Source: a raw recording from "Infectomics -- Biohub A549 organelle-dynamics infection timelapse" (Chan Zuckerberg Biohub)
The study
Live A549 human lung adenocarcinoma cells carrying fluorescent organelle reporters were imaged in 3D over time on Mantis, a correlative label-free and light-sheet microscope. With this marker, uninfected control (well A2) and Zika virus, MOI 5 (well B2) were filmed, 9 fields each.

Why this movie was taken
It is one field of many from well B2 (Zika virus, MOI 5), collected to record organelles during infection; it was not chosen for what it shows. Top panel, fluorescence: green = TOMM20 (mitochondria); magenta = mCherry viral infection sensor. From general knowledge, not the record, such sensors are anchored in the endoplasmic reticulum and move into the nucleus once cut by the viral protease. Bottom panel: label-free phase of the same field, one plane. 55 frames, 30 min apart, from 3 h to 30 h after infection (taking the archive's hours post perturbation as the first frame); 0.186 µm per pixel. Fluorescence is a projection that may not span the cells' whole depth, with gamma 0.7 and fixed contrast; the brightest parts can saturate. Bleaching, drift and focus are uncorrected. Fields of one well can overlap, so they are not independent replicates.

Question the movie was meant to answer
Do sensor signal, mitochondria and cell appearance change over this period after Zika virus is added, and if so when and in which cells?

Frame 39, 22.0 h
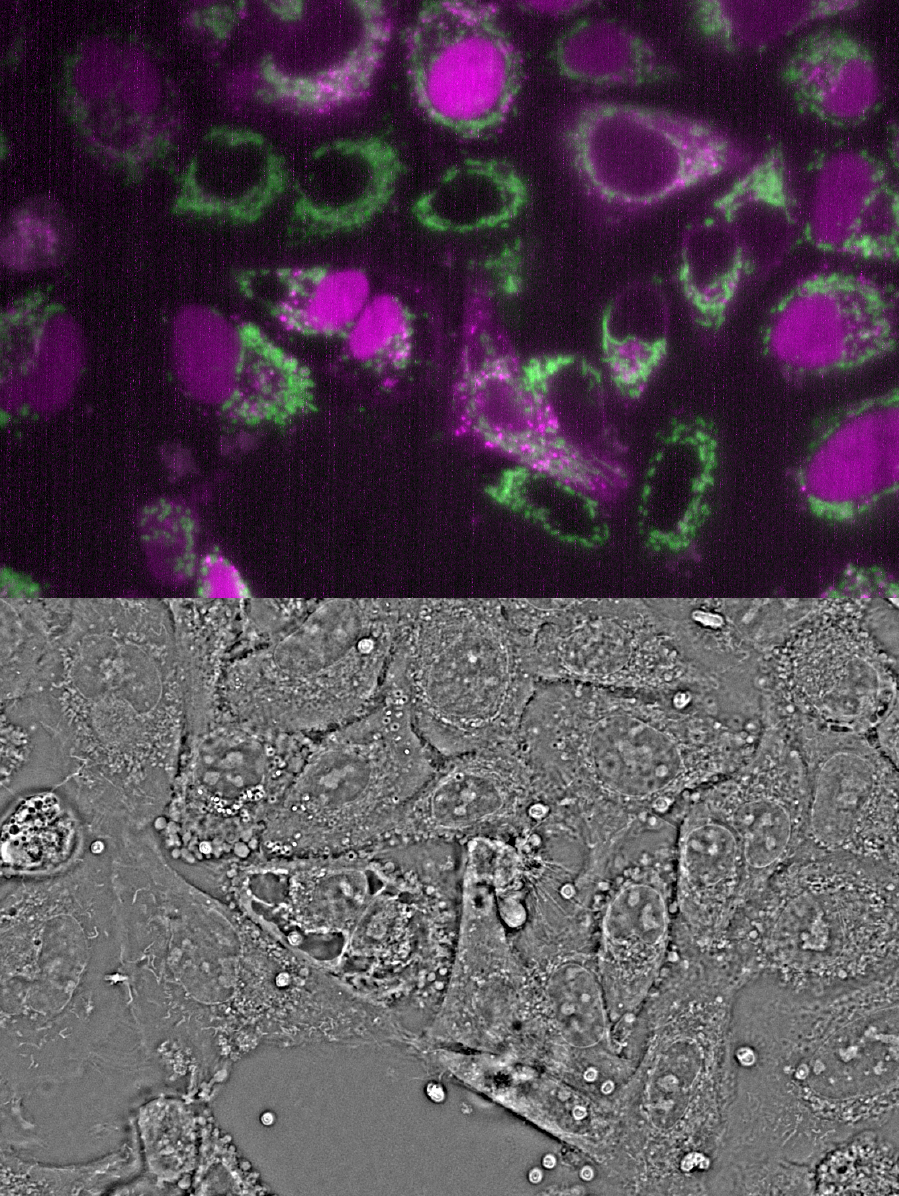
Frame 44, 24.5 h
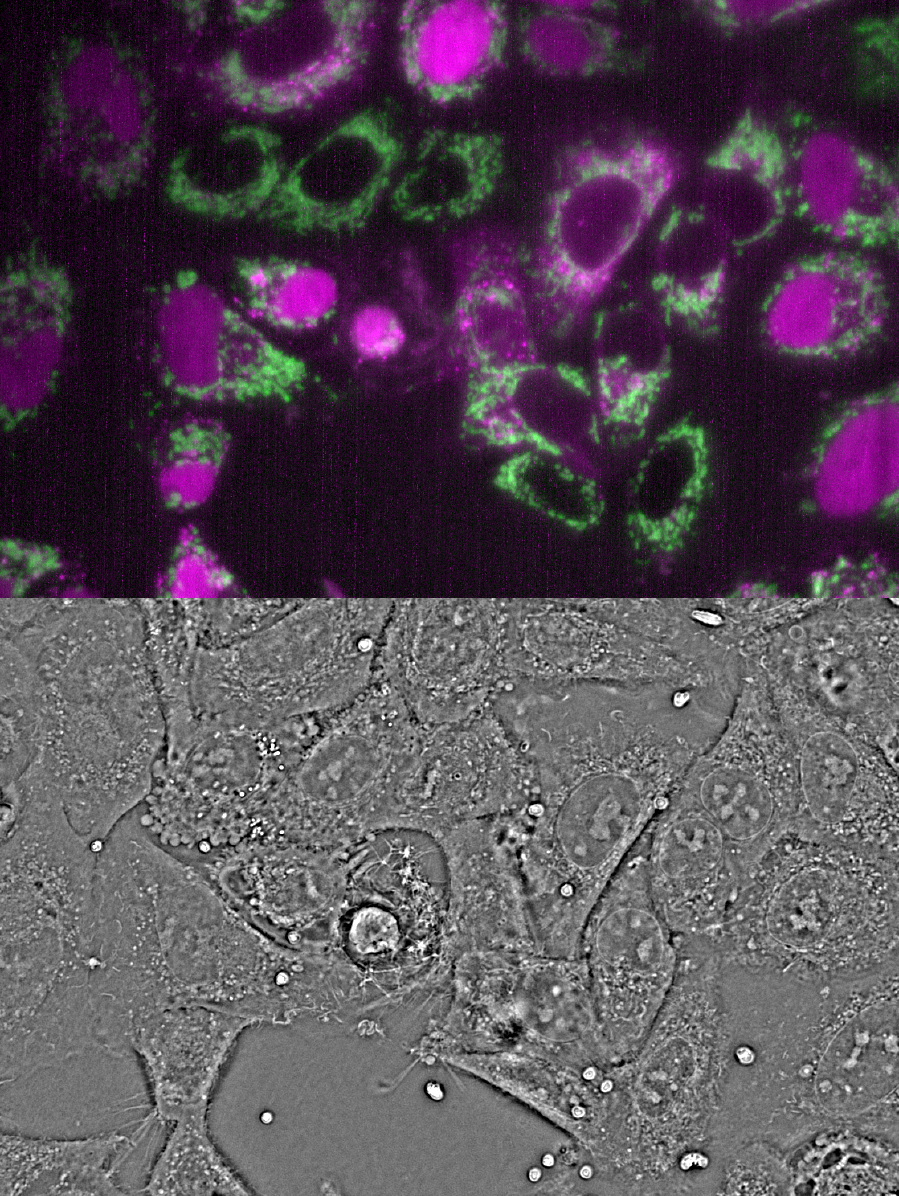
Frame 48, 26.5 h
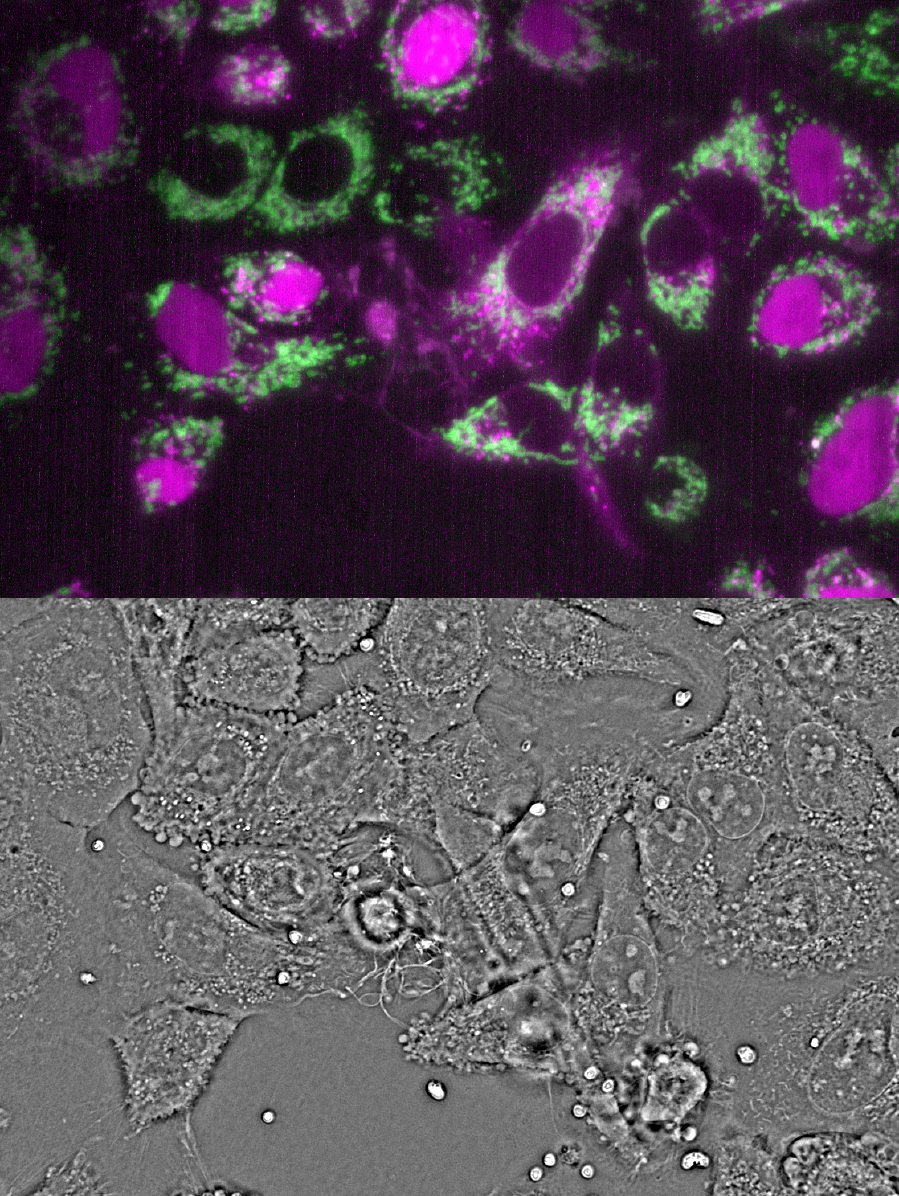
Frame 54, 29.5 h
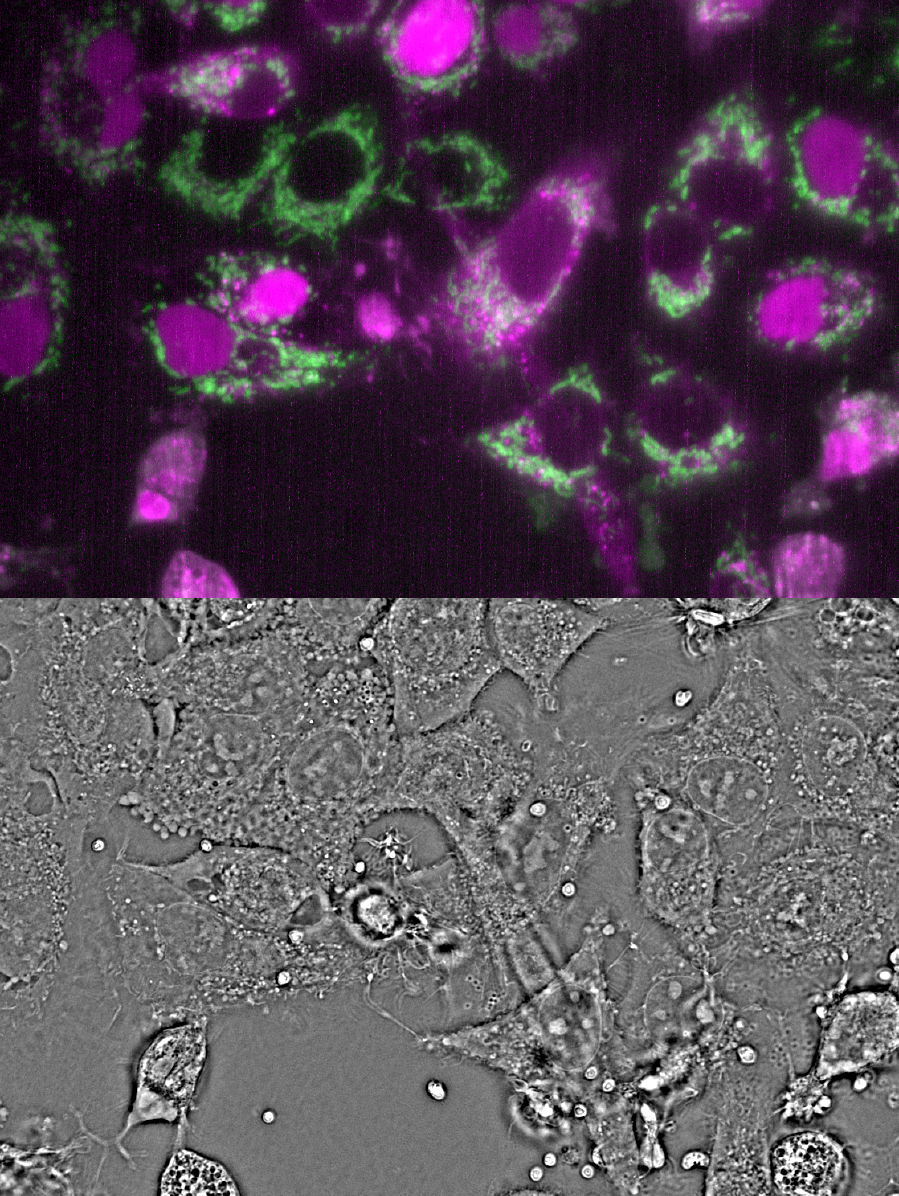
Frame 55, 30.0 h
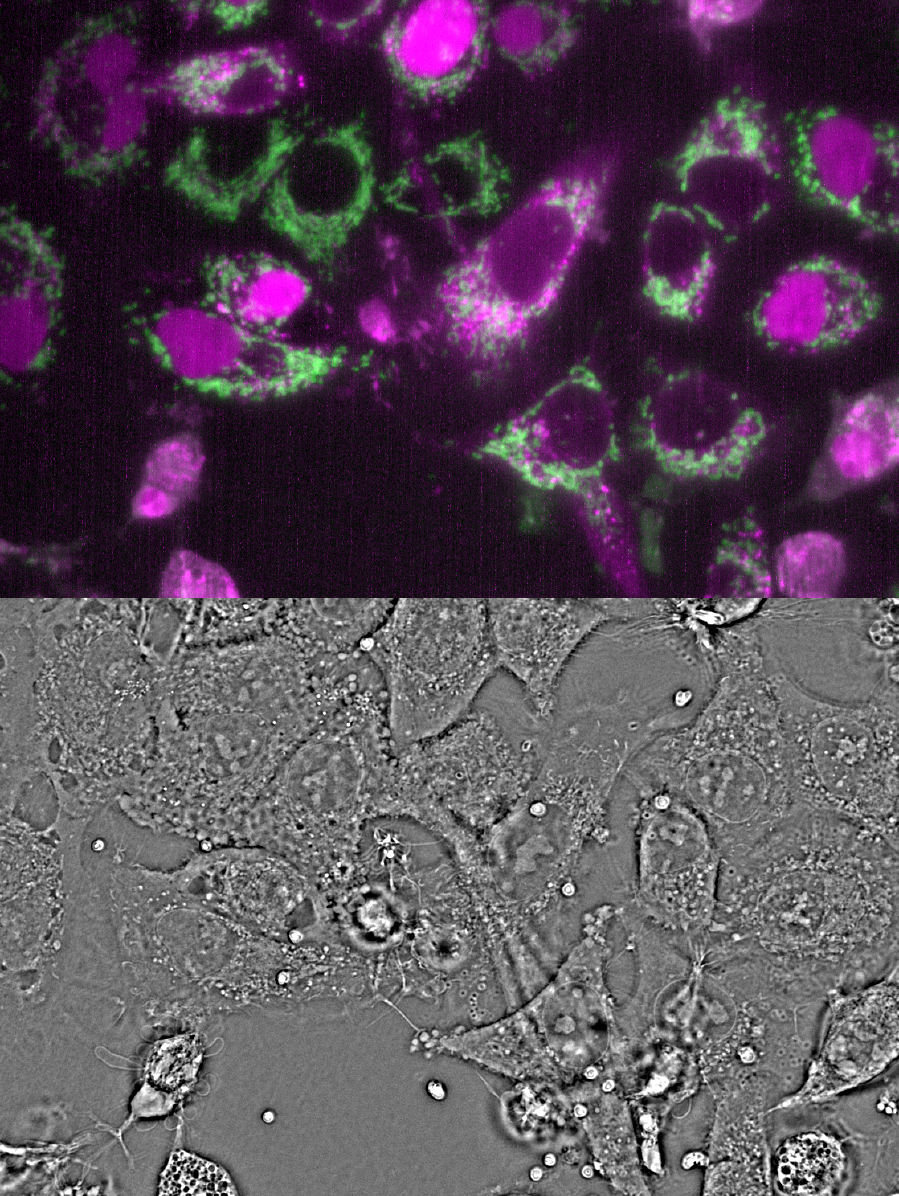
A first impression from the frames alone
A sensor-filled nucleus becomes notched on its organelle-rich side while the cell stays attached. Seen: the nucleus is smooth and oval at 16-24.5 h, but from about 26.5 h and clearly at 29-30 h it is kidney- or heart-shaped, with the notch toward the cytoplasm that holds mitochondria and sensor puncta. The cell is not blebbing. Established: kidney-shaped nuclei indented by a perinuclear replication factory with rearranged cytoskeleton are described in Zika-infected cells. Inference: here the released mCherry may double as a nuclear-shape marker, placing indentation well over 10 h after nuclear accumulation began, so the two could be successive infection stages.

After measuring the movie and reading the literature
Faint nuclear notch in an infected cell
In one Zika-exposed cell the nucleus becomes slightly more angular late in the movie, but the dent facing the organelles is shallow and does not measurably deepen, so it is at most a weak example of the bean-shaped nuclei already described for Zika.

What is missing comes first: no viral, ER or cytoskeletal label, no 3D view and no matched control segmentation. The cause of the dent is therefore untested, and the claim covers one cell.

The right-hand cell is the lower daughter of the 7.5-8 h division. Its sensor ratio climbs from 0.22 at 11.5 h to 1.11 at 20.5 h. By eye its nucleus is less oval from about 25.5 h and faintly notched at 29-30 h.

Measured over 13 frames, organelle-side depth does not rise at any of 4 thresholds. Other sides roughen at 3 of 4, area falls at 3 of 4, and solidity falls with p<0.02 at 2 of 4. A synthetic 1.5 um notch would register, a half-micrometre one would not, so a shallow notch remains possible.

The proposed sequence, release and then indentation more than ten hours later, is not supported in this lineage. The mother at 6.5 h has a 1.79 um concavity facing the organelles and the daughter at 8.5 h 1.23 um, before release. These are 2 usable frames of 8 traced; the mother looks convex at 7.0 h and other frames failed or had their deepest dent elsewhere. Control cells also show flattened organelle-side faces, though no deep heart shape by eye in two fields.

Evidence against my reading comes from field B_2_002000. One cell there curves around a mitochondria-ringed pocket. Its dent is already 0.9-1.5 um at 15.5-18 h, 0.9-1.1 um at 23-25 h and 1.5-1.8 um at 26.5-30 h, without shrinkage in that last interval. So late deepening occurs in 1 of 2 tracked cells, on an existing dent; its release onset was not measurable. Also, 14 of 49 infected objects against 2 of 24 control holes exceed 1.4 um, but with unlike and partly faulty outlines.

Imaging could produce much of the target's change. Several earlier frames are blurred, so notches would be smoothed; a projection cannot separate a dent from a tilt or an overlying organelle; sensor puncta touch the edge and shift f48 from 1.30 to 0.40 um by threshold alone. Gamma was inverted and the nuclear patches are unsaturated.

The shape itself is known. Zika-infected SNB19 nuclei are 'typically distorted into a concave bean-like shape' beside a compartment present in 79% of infected cells at 24 h (PMC8699624). In A549, Zika replication vesicles cluster on one side of the nucleus (PMC13288479), and live protease reporters are published (PMC9640912). The record says nothing on nuclear shape.

Verdict: a small late change of outline in one cell, of untested cause, with the two-stage reading unsupported. Only single-cell timing would be new, and this movie does not establish it.

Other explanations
1) Zika replication compartment dents the nucleus (known bean shape): about 0.33 for this cell. For: published morphology, pocket beside the nucleus, and the deeper notch in the other5 cell. Against: shallow here, no viral label.
2) Indentation as a distinct stage >10 h after release: about 0.07. Against: pre-release concavity in this lineage (2 usable frames); the other5 cell already reads 0.9-1.5 um at 15.5-18 h. For: in that same cell depth goes from 0.9-1.1 um at 23-25 h to 1.5-1.8 um at 26.5-30 h with area steady near 81-89 um2, a real late deepening in 1 of 2 tracked cells. It is a deepening of an existing dent; its release onset could not be measured (nucleus/ring ratio is already 1.4-1.8 in the earliest frames, where contours are unreliable).
3) Focus, projection and overlying puncta: likely contributory. f48 reads 1.30 um at 50% and 0.40 um at 80% threshold.
4) Early shrinkage or apoptosis: possible; no blebbing in this cell by 30 h, while the neighbour below blebs from f51.

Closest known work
Nearest, PMC8699624 (opened, passages): Zika in SNB19 cells; one large ER compartment beside the nucleus in 79% of infected cells at 24 h versus 23% at 12 h, toroidal in 60%; 'the nucleus is typically distorted into a concave bean-like shape adjacent to the viroplasm'. Same: shape, position, time window. Differs: shape shown mainly in fixed stained cells, no protease sensor; here live A549 without a viroplasm label. Left as new: only single-cell timing of notch versus sensor release, not established here.
PMC13288479 (opened, passages): in A549, Zika replication vesicles cluster on one side of the nucleus at the MTOC within a vimentin cage; passages returned did not mention indentation.
PMC9640912 (opened, passages): live dengue protease reporter entering the nucleus from about 8 h; no nuclear-shape analysis in the passages returned.
PMC13517270 (opened, passages): NS3 alone builds a compartment beside the nucleus; no shape timing in the passages returned.
PMC10766649 (opened, passages): SUN2 and flavivirus replication organelles; no kidney-shape statement in the passages returned.
PMC11647624 (not opened, abstract): vimentin at nuclear concavities in breast cancer cells, so notches are not specific to virus.

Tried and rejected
Threshold segmentation before about f37 (leaks) and threshold segmentation of mother/early daughter (0 of 8 frames), replaced by radial tracing (usable in part).
Population comparison: at 30 h, 14 of 49 infected objects read >=1.4 um against 2 of 24 control holes (both with visible tracing spurs, f20-f55). This runs against 'no excess in infected cells', but is not a valid test: many of the 14 are cytoplasm or dead cells, the two segmentations differ, and 23 of 47 control seeds failed, often nuclei with organelles on one side. So an infection-specific excess is neither shown nor excluded.
My earlier statement that the other5 notch was 'strong by 23.5 h' was by eye; measured depth then is 1.12 um and it is deeper later, so it is withdrawn.

